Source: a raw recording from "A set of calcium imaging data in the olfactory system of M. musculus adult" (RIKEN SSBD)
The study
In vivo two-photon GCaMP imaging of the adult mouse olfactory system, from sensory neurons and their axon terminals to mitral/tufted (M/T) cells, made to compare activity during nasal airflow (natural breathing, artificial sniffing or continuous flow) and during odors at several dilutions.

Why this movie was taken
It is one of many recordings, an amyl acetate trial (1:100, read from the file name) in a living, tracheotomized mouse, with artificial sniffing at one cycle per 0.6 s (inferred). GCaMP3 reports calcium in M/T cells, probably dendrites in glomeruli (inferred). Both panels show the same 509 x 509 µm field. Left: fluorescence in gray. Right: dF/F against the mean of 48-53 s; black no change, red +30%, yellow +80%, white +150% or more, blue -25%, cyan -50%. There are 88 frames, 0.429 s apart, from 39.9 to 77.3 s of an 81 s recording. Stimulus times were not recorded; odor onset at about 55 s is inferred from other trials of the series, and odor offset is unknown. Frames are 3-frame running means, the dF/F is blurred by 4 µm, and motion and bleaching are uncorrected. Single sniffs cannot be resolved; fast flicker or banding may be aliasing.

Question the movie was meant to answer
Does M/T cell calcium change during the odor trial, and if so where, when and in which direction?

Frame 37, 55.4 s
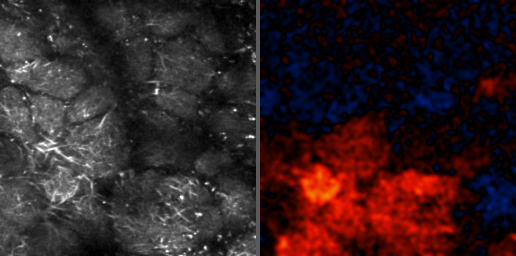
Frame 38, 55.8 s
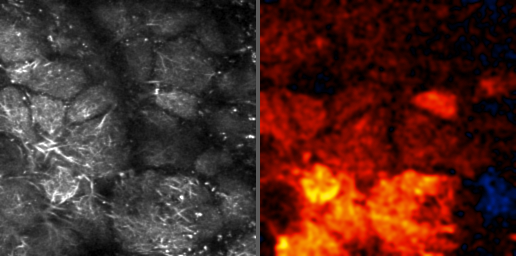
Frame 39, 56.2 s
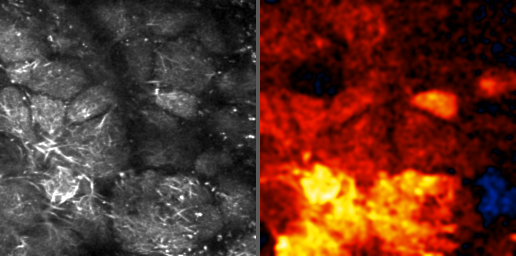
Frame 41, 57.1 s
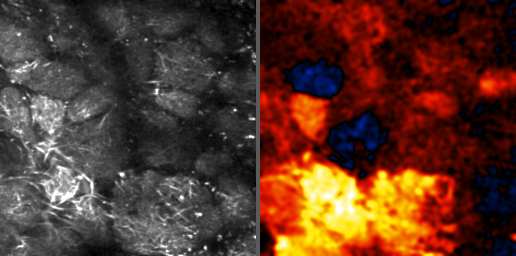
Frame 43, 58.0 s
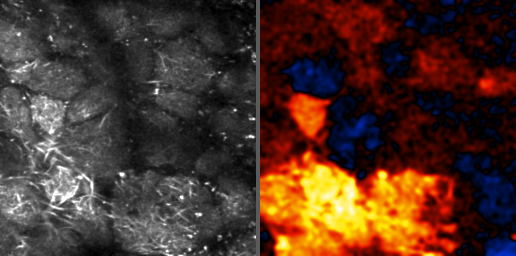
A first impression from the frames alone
The same weak-response group fires at both odor transitions. Seen: a broad, mostly weak rise covers the upper field at 55.8-57.1 s and is largely gone by 60-61 s; a similar weaker rise returns at 67.8-69.6 s. The oval glomerulus, edge patch and wedge's neighbour rise at both transitions and are weak or suppressed between them. Inference: this looks like a change detector laid over the sustained odor map. It could reflect intermediate concentration, a fast excitatory phase before inhibition catches up, or a flow or pressure pulse from valve switching acting on mechanosensitive receptor neurons. The last would be a confound that exact repetition across trials cannot exclude.

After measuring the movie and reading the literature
Two spots respond to odor start and stop
In one mouse's smell centre, two of 20 measured areas clearly brightened both when an odor began and when it apparently ended, in all three recordings, while the faint glow around them was not one recurring group.

The deciding tests cannot be run: there is no blank, stimulus trace or other dilution here. What follows concerns one field of one mouse in three trials.

When the odor reaches this bulb, several glomeruli switch on strongly and stay on. Others fire only as it comes and, apparently, as it goes. Of 20 hand-drawn regions, 2 (oval glomerulus, edge patch) rise by at least 15 points at both transitions in all three trials. Five do so at 10 points, adding the wedge's left neighbour and two weak regions the reader did not name. The oval gains 57%, sinks to -10%, then climbs 58 points; the edge patch gains about 30 both times. The gray panel agrees. Running means and aliasing cannot make rises this large or this far apart, but they blur timing by about a frame.

The diffuse glow is not demonstrably one group. It rises at both moments, but the upper dark band gains 19% at onset and 1 point at offset. Outside oval and edge the two maps correlate 0.00-0.34, though each repeats at 0.61-0.87. Weak transients overlap no more than chance (78 blocks against 69, p = 0.28). Strong ones do (21 against 4, p < 0.01).

Why fire twice? I first favoured preference for an intermediate concentration. The simple form fails: using a strong glomerulus as a crude proxy, the oval is near zero at low levels while odor builds but about 40% at the same level while it fades, and the edge patch does not lead the oval at onset as mirror order requires. The proxy lags and adapts, so concentration tuning survives only with lag. I therefore favour, at about 50%, a ramp-dependent balance of excitation and inhibition, without separating its versions.

A valve pressure pulse was the reader's worry. A pre-odor pattern at the alias of a 0.6 s sniff repeats at r about 0.9. It matches the offset map at 0.02 but the onset map at 0.35, and the oval and left neighbour are themselves sniff-modulated. Flow is weakened, chiefly at offset, not excluded. Rebound fits the oval, but not the edge patch or left neighbour, which were not suppressed.

Seen: two rises, in two regions robustly. Untested: cause, mechanism and the identity of the offset. The source paper was not found. The nearest paper opened, PMC11908152, reports non-monotonic mitral/tufted glomeruli at steady concentrations. Offset glomeruli and direction-selective change units are also in print. Only the equal double response was not in what I read: a new case of a known kind.

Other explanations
1. Flow or pressure pulse from valves, about 18%. FOR: exact repetition; no blank; the presumed sniff-locked map correlates 0.35 with the onset map and 0.44 with onset minus plateau; the oval (0.012-0.013) and especially the left neighbour (0.017-0.023) are sniff-modulated. AGAINST: that map (pre-odor 0.66 Hz, repeat r 0.90-0.92, control frequency 0.01-0.12) correlates 0.02 with the offset map; two of the most modulated spots barely rise at onset (+4% each), and their offset changes are returns from -8% and -15% to near baseline; edge is little above control (0.007-0.008 against 0.005-0.006). It is only an alias, attenuated to 0.19, and phase-locking is not pulse sensitivity: weakened, not excluded.
2. Post-inhibitory rebound at offset, about 14%. FOR: oval; lower-right region (-3%, then 17 points up). AGAINST: edge and left neighbour rise without suppression; the small right glomerulus gains 41 points without suppression; the upper-left glomerulus is suppressed and only recovers; plateau and offset maps correlate -0.07 to 0.20. It explains offset only.
3. Dedicated two-way change detector, about 8%. Same traces; needs concentration steps.
4. Optical, focus or processing artefact: under 2% for oval and edge, about 10% for the diffuse field. The 3-frame mean smears timing by about a frame and could blur order; it cannot create two separate rises about 28 frames apart. Aliased sniffing is too small: 0.013 for the oval, about 0.07 after undoing the attenuation (my arithmetic), against 0.57. Colour scaling is excluded by the gray panel. Blur and out-of-focus light could contribute to the diffuse field; axial motion is not measured.
5. Other or unknown, about 8%.

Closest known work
Nearest: PMC11908152 (opened, text only). Same: two-photon mitral/tufted glomeruli, many rising then falling with concentration (39% of categorised cases) beside suppressed ones. Differs: awake mice, steady concentrations; the text I read does not describe a transient at both onset and offset. Left as new: only that description, in 2 of 20 regions of one field.
PMC3578271 (passages): isoamyl acetate; glomerular regions 87% ON, 11% inhibited, 2% OFF. Same: offset responses. Differs: no ON-and-OFF class in the passages read.
PMC6397952 (passages): mitral/tufted cells signal concentration increments or decrements, direction selective. Differs: here the same spot responds in both directions.
PMC8059884 (passages): transient, facilitating and biphasic glutamate input; no onset-plus-offset pattern in the passages read.
PMC3610170 (passages): awake onset and offset responses tied to sniff bursts; here sniffing is artificial (inferred).
PMC8127944 (passages): its tracking measure leaves out plume onset and offset.
PMC13116878 (passages): cites airflow responses in about 50% of glomeruli, varying between glomeruli.

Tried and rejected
Drift, duplicate frames and colour scale: not the cause. Single-trial noise: 3 of 3 trials agree for oval and edge. One recurring diffuse group: not supported. My earlier count of three spots: narrowed, since the left neighbour misses 15 points at offset in 2 of 3 trials and two unnamed weak regions pass 10 points. One fixed intermediate concentration with mirror-image order: failed. Sniff-locked map as cause: not supported at offset (0.02), weakly positive at onset (0.35). Rebound as a general rule: not supported.

